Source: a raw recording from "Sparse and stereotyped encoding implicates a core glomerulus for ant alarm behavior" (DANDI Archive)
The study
The authors image odour-evoked calcium signals in the antennal lobe of living clonal raider ants (Ooceraea biroi), giving alarm pheromones, general odorants or a paraffin oil control, to learn how alarm pheromones are represented across glomeruli and how alike this is between individuals.

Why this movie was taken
It is one of many recordings in the unilateral alarm pheromone set, made to compare odours and ants; it was not chosen for what it shows and may be uneventful. A worker 92-99 days into adulthood expresses GCaMP6s in olfactory sensory neurons (ObirOrco-QF2, 15xQUAS-GCaMP6s; the line also carries ie1-DsRed); brightness rises with calcium in their axons. 12% 6-methyl-5-hepten-2-one is given from 2.3 to 7.3 s. Right antennal lobe; up is lateral, right is anterior, though the picture may be rotated or mirrored. Two-photon, 40 volumes about 1.2 s apart, 0-47.18 s; 0.385 µm per pixel, each panel about 148 µm wide. Left: fluorescence, maximum projection of 8 of 33 planes (35-140 µm deep), dim planes brightened. Right: largest dF/F among those planes against the first two volumes, black 0% or less to white +174%; falls are not shown. Depth is lost. Sideways shifts were corrected, but not depth drift or bleaching; movement can leave speckle, patches or bright edges.

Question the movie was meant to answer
Does calcium in the antennal lobe change around the odour pulse, and if so where, when and for how long?

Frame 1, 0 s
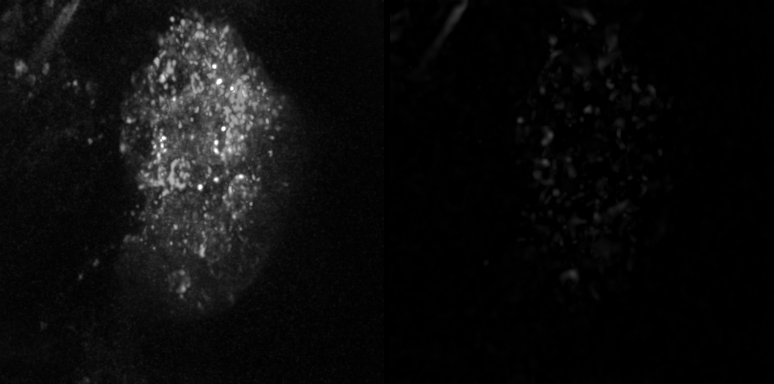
The antennal lobe is the ant's first olfactory relay, and here its sensory input is at rest, about two seconds before the odour. Olfactory sensory neurons send axons from the antenna into the lobe, where neurons with the same receptor generally converge on a shared glomerulus; clonal raider ants have roughly 500. Orco is the co-receptor that odorant receptors need to form working channels, so GCaMP6s reports calcium entering the axons and terminals of Orco-expressing neurons when they fire. Projection neurons and local interneurons are unlabelled, so their activity is not seen.

The axons already glow with resting GCaMP6s, filling an oval lobe with granular signal. In places they form rings or clusters, probably terminals outlining individual glomeruli. Differences in resting brightness may reflect indicator level, terminal density or depth as much as calcium.

No glomerulus stands out as active: the dF/F shows only faint, scattered speckle. This volume is half of its own baseline, so small differences are expected from noise, movement or spontaneous firing, and a streak outside the lobe brightens too. The pulse tests whether 6-methyl-5-hepten-2-one, an alarm compound in several ants, recruits few or many glomeruli, and for how long.

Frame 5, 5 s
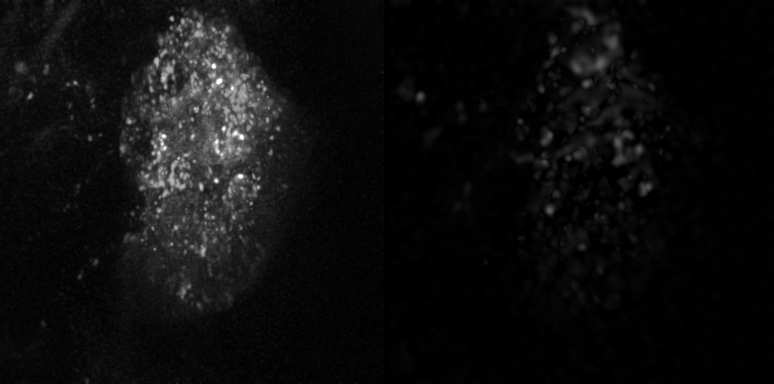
No sensory response can yet be separated from movement about 2.5 s after the odour starts. dF/F stays near baseline through 4 s, with only weak, shifting speckle, then at 5 s rises in a rounded patch near the lateral end of the lobe and in a cluster midway along its anterior side. The lateral patch is brighter around its edge than in its centre, and its size, roughly 15-20 µm, would fit one glomerulus or a few neighbours with terminals in an outer shell.

If this is the response beginning, odorant is opening receptor-Orco channels in the antenna, and the resulting spikes are letting calcium into the terminals. However, speckle roughly doubles across the lobe in the same volume, spots outside the lobe brighten too, and neither region becomes brighter than the rest of the lobe in the fluorescence. A small depth shift could produce all of this, although a weak rise in a dim plane could be hidden.

A true response should stay when the speckle subsides.

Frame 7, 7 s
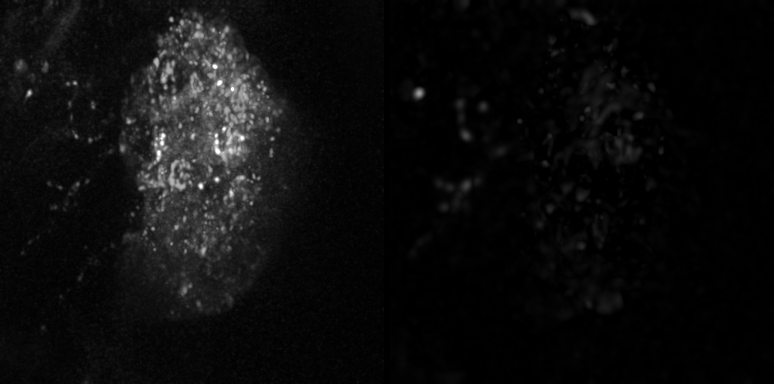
The first sign of a real sensory response is in the anterior cluster, because it alone partly survives when the movement signal falls. At 6 s the lateral patch persists and the anterior cluster strengthens into a partial ring, as expected from terminals around a glomerulus, but speckle is still widespread. By 7 s, about 5 s after odour onset, the speckle and the lateral patch drop back almost to baseline, while the anterior cluster remains faintly traceable.

The anterior terminals also become slightly brighter than the rest of the lobe in the fluorescence from 6 to 7 s. Their lower dF/F at 7 s is therefore unlikely to be calcium leaving the terminals, through receptor adaptation or presynaptic inhibition; tissue returning toward its baseline depth explains the shared drop better. The lateral patch, which vanishes with the speckle, was probably movement. A faint new patch near the medial end has yet to repeat.

Posterior to the lobe, beaded, branching processes brighten from 6 s and stay visible at 7 s, when the lobe's speckle has gone. They look like fine neurites, either active or moving slowly into the imaged depths; their identity is unclear.

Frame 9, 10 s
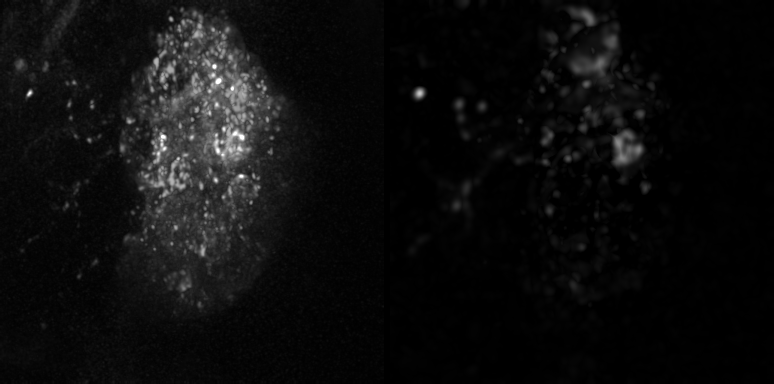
The sensory response becomes clear in the anterior cluster and keeps growing, although the odour pulse ended at 7.3 s. The cluster stands out at 8 s, when speckle is still low, and by 10 s forms a compact, broken ring. Its terminals brighten steadily in the fluorescence, to about a fifth above the rest of the lobe, so calcium is probably accumulating in the sensory terminals of one glomerulus.

Laterally, a weak signal at 8 s grows into a rounded patch by 10 s, but it returns with the speckle and its terminals do not brighten relative to the lobe, so it probably reflects depth shift rather than input.

Odorant that arrives late or lingers at the antenna, or continued receptor firing, could make the anterior rise continue past the pulse; slow GCaMP6s decay alone would not explain growth from 8 to 10 s.

The faint medial patch of 7 s does not repeat, so it was probably not a response. The posterior neurites change pattern slightly, with a thin process now traceable toward the lobe.

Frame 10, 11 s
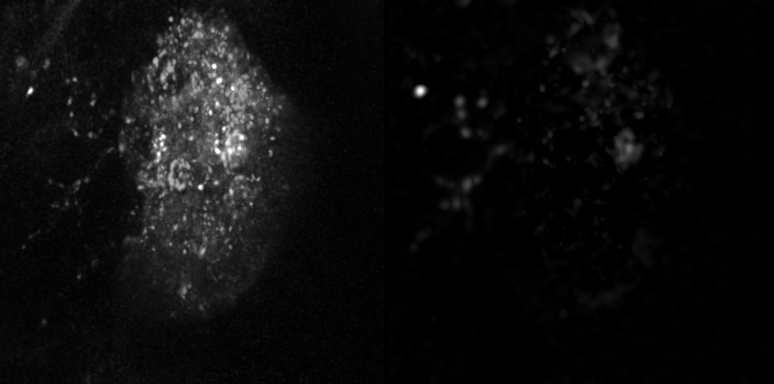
The sensory axons of the anterior glomerulus are probably still gaining calcium about 4 s after the pulse ends, even though the dF/F looks weaker. The glomerulus keeps its position and broken outline at about half its 10 s dF/F, but its terminals become brighter still in the fluorescence, to almost 30% above the rest of the lobe. No new glomerulus joins it.

The dF/F loss is therefore unlikely to mean falling receptor drive or calcium being pumped out of the terminals. Speckle falls across the lobe in the same volume and the lateral patch fades to remnants along its medial edge and anterior side, as they would if tissue moved back toward its baseline depth. A faint band along the lobe's medial margin fits continued movement.

The posterior neurites instead brighten slightly, with beads and a branch point now clearer. They do not follow the shift seen in the lobe, which leaves room for activity with its own timing.

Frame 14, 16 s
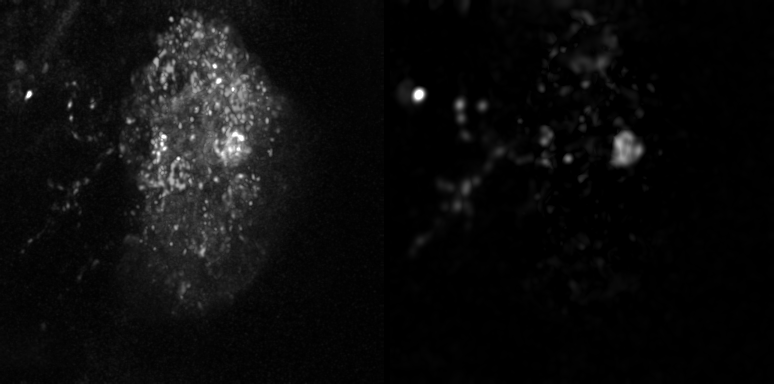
The sensory axons of the anterior glomerulus keep accumulating calcium, almost 9 s after the pulse. The terminals brighten gradually through all four volumes, from about 30% to almost 50% above the rest of the lobe, and dF/F, held down through 13 s, climbs at 15 and 16 s to its highest so far. The signal fills into a compact patch about 12-15 µm across, probably one glomerulus. Speckle stays low throughout, so this is among the clearest evidence that the rise is not movement.

A rise this late cannot be slow GCaMP6s decay. Lingering odorant or prolonged receptor firing could drive continuing calcium entry; renewed firing unrelated to odour is less likely for such a smooth climb. Bright terminals just posterior to this glomerulus dim as it brightens, so some depth drift continues.

The lateral patch fades through 13 s and only partly recovers by 16 s, and the medial band strengthens at 12 s, then vanishes. A small spot in mid-lobe persists from 13 s, and a weak cluster at the lobe's posterior side is clearest at 16 s; neither is yet a convincing response. The posterior neurites stay above baseline.

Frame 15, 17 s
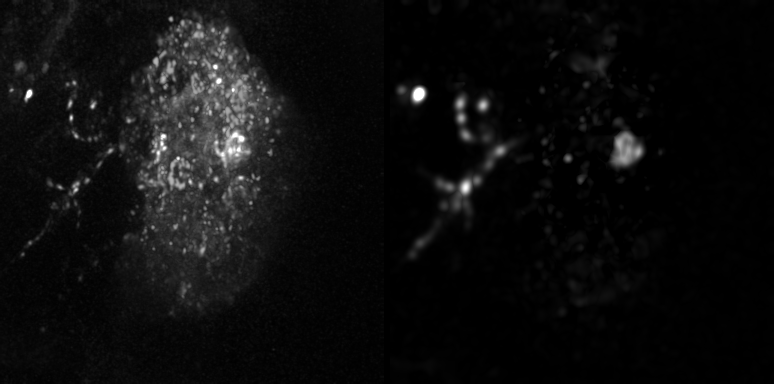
The sensory axons of the anterior glomerulus hold their calcium at or slightly above the 16 s level almost 10 s after the pulse, with the same compact outline, so the rise is sustained rather than a single-volume flicker. The lateral patch fades again to a faint remnant, which weakens the case that it is a second responding region.

The largest change is outside the lobe. The posterior neurites more than double in dF/F together, including the branch point, side branches and the separate curved row of beads, and one process can now be traced almost to the lobe's edge. A shared calcium rise spreading through connected branches would do this. A depth shift could also bring them into view, but the lobe's speckle does not increase in this volume, which makes activity somewhat more likely. Nothing ties their timing to the odour, so they cannot be counted as an odour response, and their cell type is unknown.

The weak posterior cluster inside the lobe largely disappears, so it was probably not a response, while the small mid-lobe spot persists.

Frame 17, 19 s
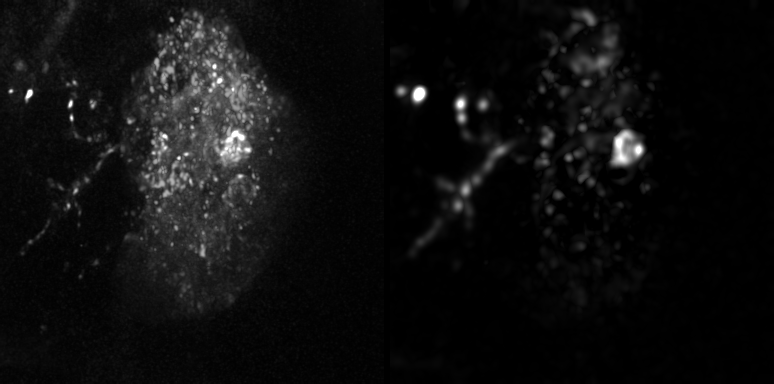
The sensory axons of the anterior glomerulus reach their highest dF/F so far about 12 s after the pulse ended. They hold steady at 18 s, then brighten within one volume to a nearly closed rim around a dimmer core, with a hot spot on the anterior side. This outline supports terminals concentrated in the shell of one glomerulus, as in honeybees, whose receptor axons branch mainly in the outer region (PMC4148592). The terminals brighten by much less in the fluorescence, so calcium may still be climbing slowly, but most of the step is probably movement.

At 19 s speckle spreads across much of the lobe and bright terminals on its posterior side rearrange. Widespread weak activation cannot be excluded, but such scattered, sub-glomerular spots fit a depth shift better. The lateral patch almost vanishes at 18 s and returns at 19 s as a diffuse arc with the speckle, so it is probably moving in and out of the imaged depths. A streak at the lobe's lateral tip, present at both times, lies on an edge and is probably movement.

The posterior neurites are brightest at about 18 s, then dim unevenly.

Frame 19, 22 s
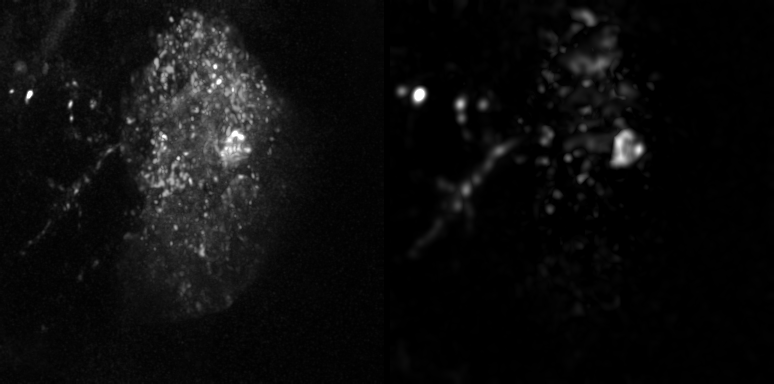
The sensory axons of the anterior glomerulus keep their calcium high almost 15 s after the pulse, with only a slight fall. The rim and its anterior hot spot hold at 21 s and soften a little at 22 s, so the step at 19 s was sustained. Such a plateau outlasts what GCaMP6s decay alone would give, and lingering odorant or continued receptor firing probably maintains it, though a lasting depth offset could inflate it.

A weak, smooth band running posteriorly from this glomerulus, barely visible at 19 s, becomes clearer by 22 s. It could be an axon bundle supplying the glomerulus or weakly active neighbouring neuropil, but tissue drift could also expose it.

The lateral patch keeps its diffuse arc through all three volumes, steadier than before. Scattered speckle thins, and the posterior neurites dim gradually without changing shape. Signal along the lobe's medial margin at 21 s is gone by 22 s, so it was probably movement rather than a new response.

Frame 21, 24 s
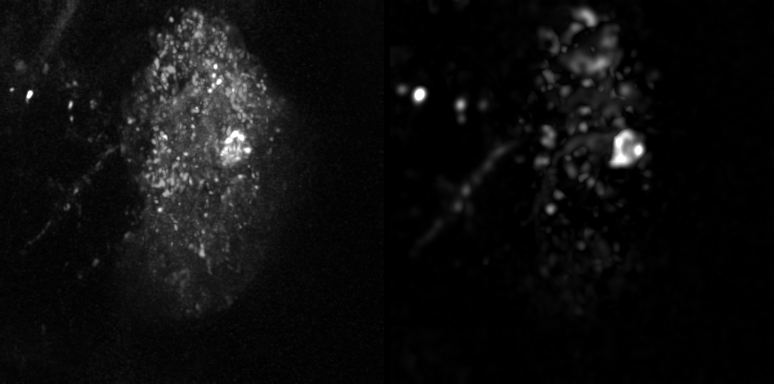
The sensory axons of the anterior glomerulus still hold their raised calcium about 17 s after the pulse. Their dF/F holds at 23 s, then at 24 s the rim and anterior hot spot reach or exceed the 19 s level around a still dimmer core. Renewed receptor firing could add calcium, but most of this step is probably movement: speckle spreads through the lobe in the same volume, and terminals at its medial end change pattern in the fluorescence, as they would if depth shifted.

The weak band beside this glomerulus now resolves into a smooth, continuous process that runs posteriorly, then bends medially. This shape favours an axon bundle over neighbouring neuropil, perhaps carrying the glomerulus's sensory axons. It appears when speckle is strong, so drift alone could have exposed it, and whether its calcium rises is uncertain.

The lateral patch brightens with the speckle, as before. The posterior neurites keep dimming as the glomerulus brightens, so their signal does not follow its activity.

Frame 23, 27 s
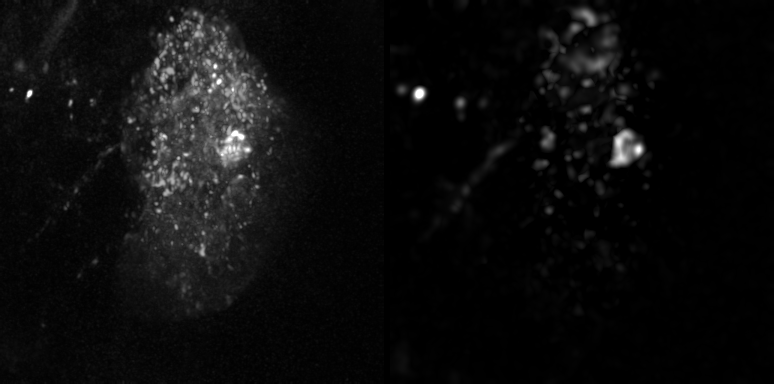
The sensory axons of the anterior glomerulus keep most of their calcium almost 20 s after the pulse. The 24 s level holds at 25 s, then by 27 s the rim's dF/F dims moderately while keeping its shape and anterior hot spot. The terminals scarcely dim in the fluorescence relative to the rest of the lobe, and the lateral patch and speckle weaken in the same volume, so a shared depth shift explains this better than falling receptor drive or calcium clearance.

The smooth process beside the glomerulus breaks up at 25 s and is almost gone by 27 s. Faster calcium clearance in axons than in terminals is possible, but brief exposure by drift is more likely, because it fades with the speckle. A faint arc on the medial margin at 25 s also vanishes, so it was probably movement. The posterior neurites continue to fade gradually, at their own pace.

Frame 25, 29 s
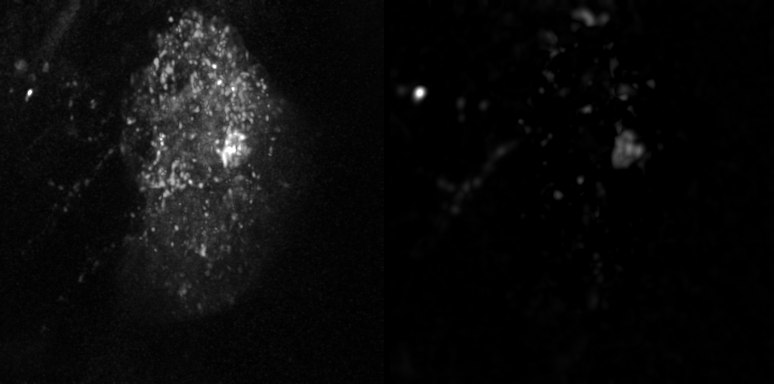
The sensory axons of the anterior glomerulus remain above baseline almost 22 s after the pulse, but their dF/F falls sharply within one volume. At 28 s the rim and anterior hot spot hold or brighten slightly. By 29 s the signal is down by about 60%, and the dim core and bright rim give way to a more even patch, while the terminals stay just as bright in the fluorescence but in a new arrangement.

A depth shift, rather than calcium clearance, therefore explains the step: the lateral patch and most speckle vanish together, posterior terminals rearrange, and the posterior neurites regain a side branch. The even patch resembles that at 16-17 s, so the higher 19-28 s plateau was probably inflated by depth offset. The glomerulus is now almost alone above baseline, which supports prolonged input to it and argues against input to the lateral region. The smooth process returns faintly at 28 s, then disappears, as brief exposure by drift would predict.

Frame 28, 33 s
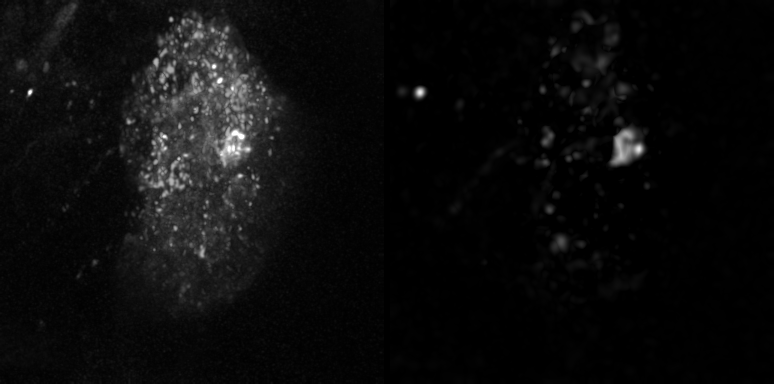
The sensory axons of the anterior glomerulus still hold raised calcium about 25 s after the pulse, and most of the drop at 29 s reverses. The glomerulus brightens at 30 s, dims at 31 s, then at 33 s regains a strong signal with its anterior hot spot, though its shape stays much the same. The lateral patch follows each step, returning as a weak, diffuse arc at 30 and 33 s but nearly absent at 31 s. Such shared swings suggest tissue moving between depths rather than calcium rising and falling in both regions, so the true level is uncertain, but the glomerulus stays well above baseline at both extremes. Lingering odorant or prolonged receptor firing probably sustains it.

A small spot appears in the medial lobe at 31 s within a loose ring of weak patches, and it strengthens at 33 s as the rest of the ring fades. Coming about 24 s after the pulse, it is doubtful as an odour response. The posterior neurites lose their side branch and fade, while the smooth process beside the glomerulus reappears faintly, again as drift would predict.

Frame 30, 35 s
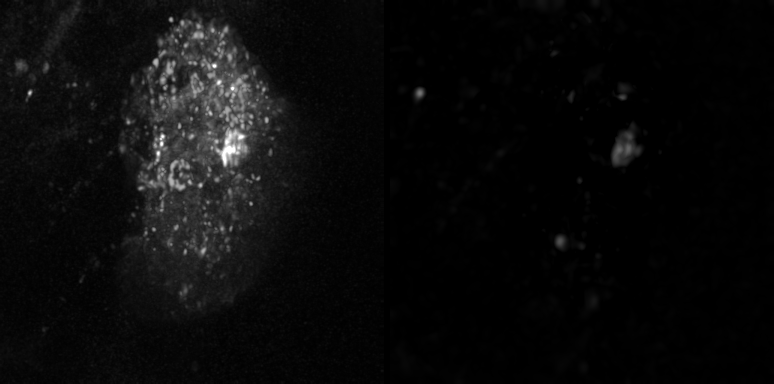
The sensory axons of the anterior glomerulus still hold raised calcium almost 28 s after the pulse, and this volume is among the stronger evidence that the signal is real. The glomerulus keeps its rim and anterior hot spot at 34 s. By 35 s its dF/F has roughly halved to a more even patch, while its terminals stay bright in the fluorescence.

Calcium clearance alone is unlikely to cause this step. The lateral arc, most speckle and the smooth process nearly vanish in the same volume, and a ring of posterior terminals sharpens, repeating the 29 s pattern. The tissue has probably shifted back toward its baseline depth, since little else now differs from baseline. The lower level is therefore probably the better estimate of this glomerulus's calcium, and lingering odorant or prolonged receptor firing could sustain it.

A small spot in the medial half of the lobe also survives all three volumes, but its link to the odour is unclear. The posterior neurites fade further.

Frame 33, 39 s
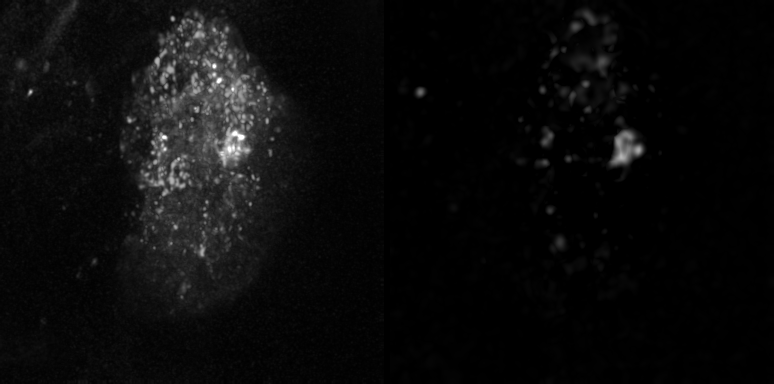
The sensory axons of the anterior glomerulus still hold raised calcium almost 32 s after the pulse, but its renewed brightening is probably not all calcium. The lower, even signal of 35 s largely persists at 36 s while little else differs from baseline, which strengthens the case for real, prolonged input. At 38 s the bright rim and anterior hot spot return, and by 39 s the glomerulus is brighter still, with a short tail on its medial side.

The lateral patch reappears with it, first as faint patches and then as a broken arc. Speckle spreads along the posterior side, and the ring of posterior terminals loses its outline in the fluorescence. This repeats the earlier swings, so tissue is probably moving away from its baseline depth again; renewed firing in both regions is possible but less likely.

The posterior neurites are now almost undetectable and do not return with this shift, so their signal is not tied simply to the same movement. The small medial spot persists, though weaker.

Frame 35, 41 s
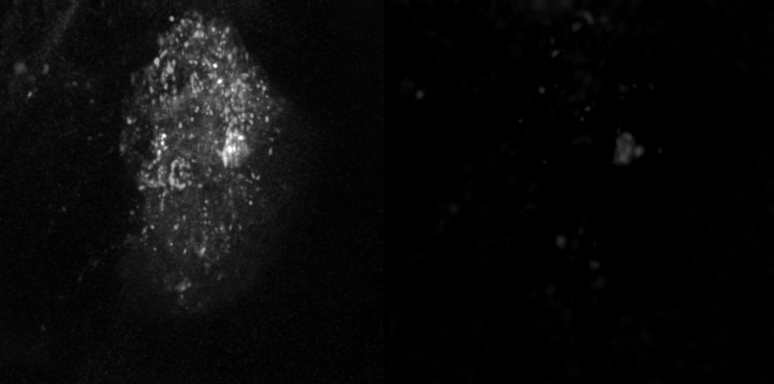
The sensory axons of the anterior glomerulus still hold raised calcium almost 34 s after the pulse, but the bright phase of 38-39 s has ended. The glomerulus loses its medial tail and dims by about a third at 40 s, then by 41 s its dF/F falls by more than half.

Tissue returning toward its baseline depth probably explains most of this step, because the terminals keep almost the same brightness relative to the rest of the lobe; calcium clearance can have contributed little. The lateral arc and most speckle fade in the same volume, as does a spot posterior to the lobe, while the ring of posterior terminals sharpens again, much as at 29 and 35 s. The glomerulus again stands out when little else differs from baseline, which supports prolonged input from lingering odorant or continued receptor firing.

With the signal lower, the anterior hot spot separates from the main patch as a small knob, perhaps a distinct cluster of terminals or part of a neighbouring glomerulus. The small medial spot persists, still without a clear link to the odour.

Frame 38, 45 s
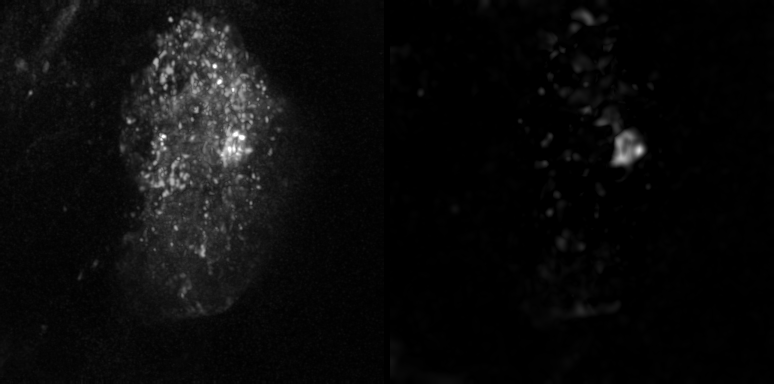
The sensory axons of the anterior glomerulus still hold raised calcium almost 38 s after the pulse. At 42 s the glomerulus, with its knob, is slightly brighter than at 41 s and nearly alone above baseline, apart from the small medial spot. That again supports prolonged input, from lingering odorant or continued receptor firing.

The strong brightening at 44 and 45 s is less secure as calcium. The rim and anterior hot spot intensify as the lateral arc and speckle return across the lobe and the ring of posterior terminals loses its outline. The lobe's medial margin also sharpens into a smooth edge that brightens in dF/F, which points to tissue leaving its baseline depth again rather than new firing.

A weak patch appears just lateral to the glomerulus and joins its rim. It could be neighbouring terminals or part of an axon bundle, but its arrival with the shift makes a new response doubtful. The posterior neurites stay near baseline.

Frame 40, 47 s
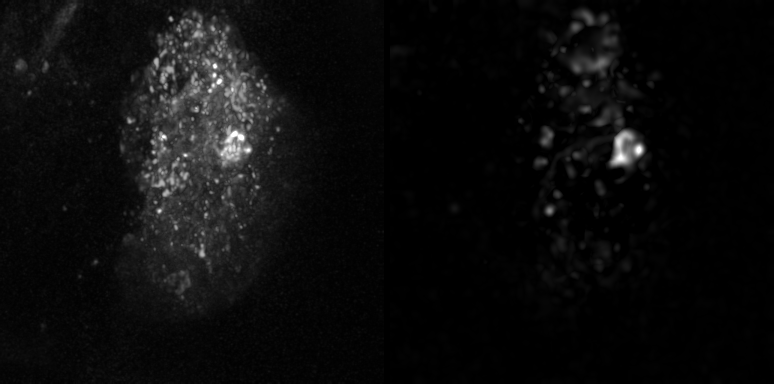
The sensory axons of the anterior glomerulus end the recording with calcium still raised almost 40 s after the pulse. The rim and anterior hot spot intensify through 46 and 47 s, to the strongest dF/F since 28 s though below that of 24 s, and depth shift probably inflates this late peak. The lateral patch swells in step into a broad, broken ring, and speckle spreads over much of the lobe, while the medial edge seen at 45 s vanishes.

The smooth process returns at 46 s and by 47 s again runs posteriorly from the glomerulus before bending medially. Its repeated course supports a real axon bundle, perhaps serving this glomerulus, but its appearance during shifts leaves its calcium uncertain.

Overall, sensory input becomes distinguishable from movement 5-6 s after odour onset in one anterior glomerulus, builds slowly for more than 10 s and lasts to the end. The lateral patch comes and goes with the speckle and is probably movement rather than a second response. In a second trial of this odour in the same ant, and in two other ants, a similarly placed glomerulus also brightens from about 7-10 s and stays bright, so lingering odorant or prolonged firing is more likely than unrelated activity, although no oil control was compared.

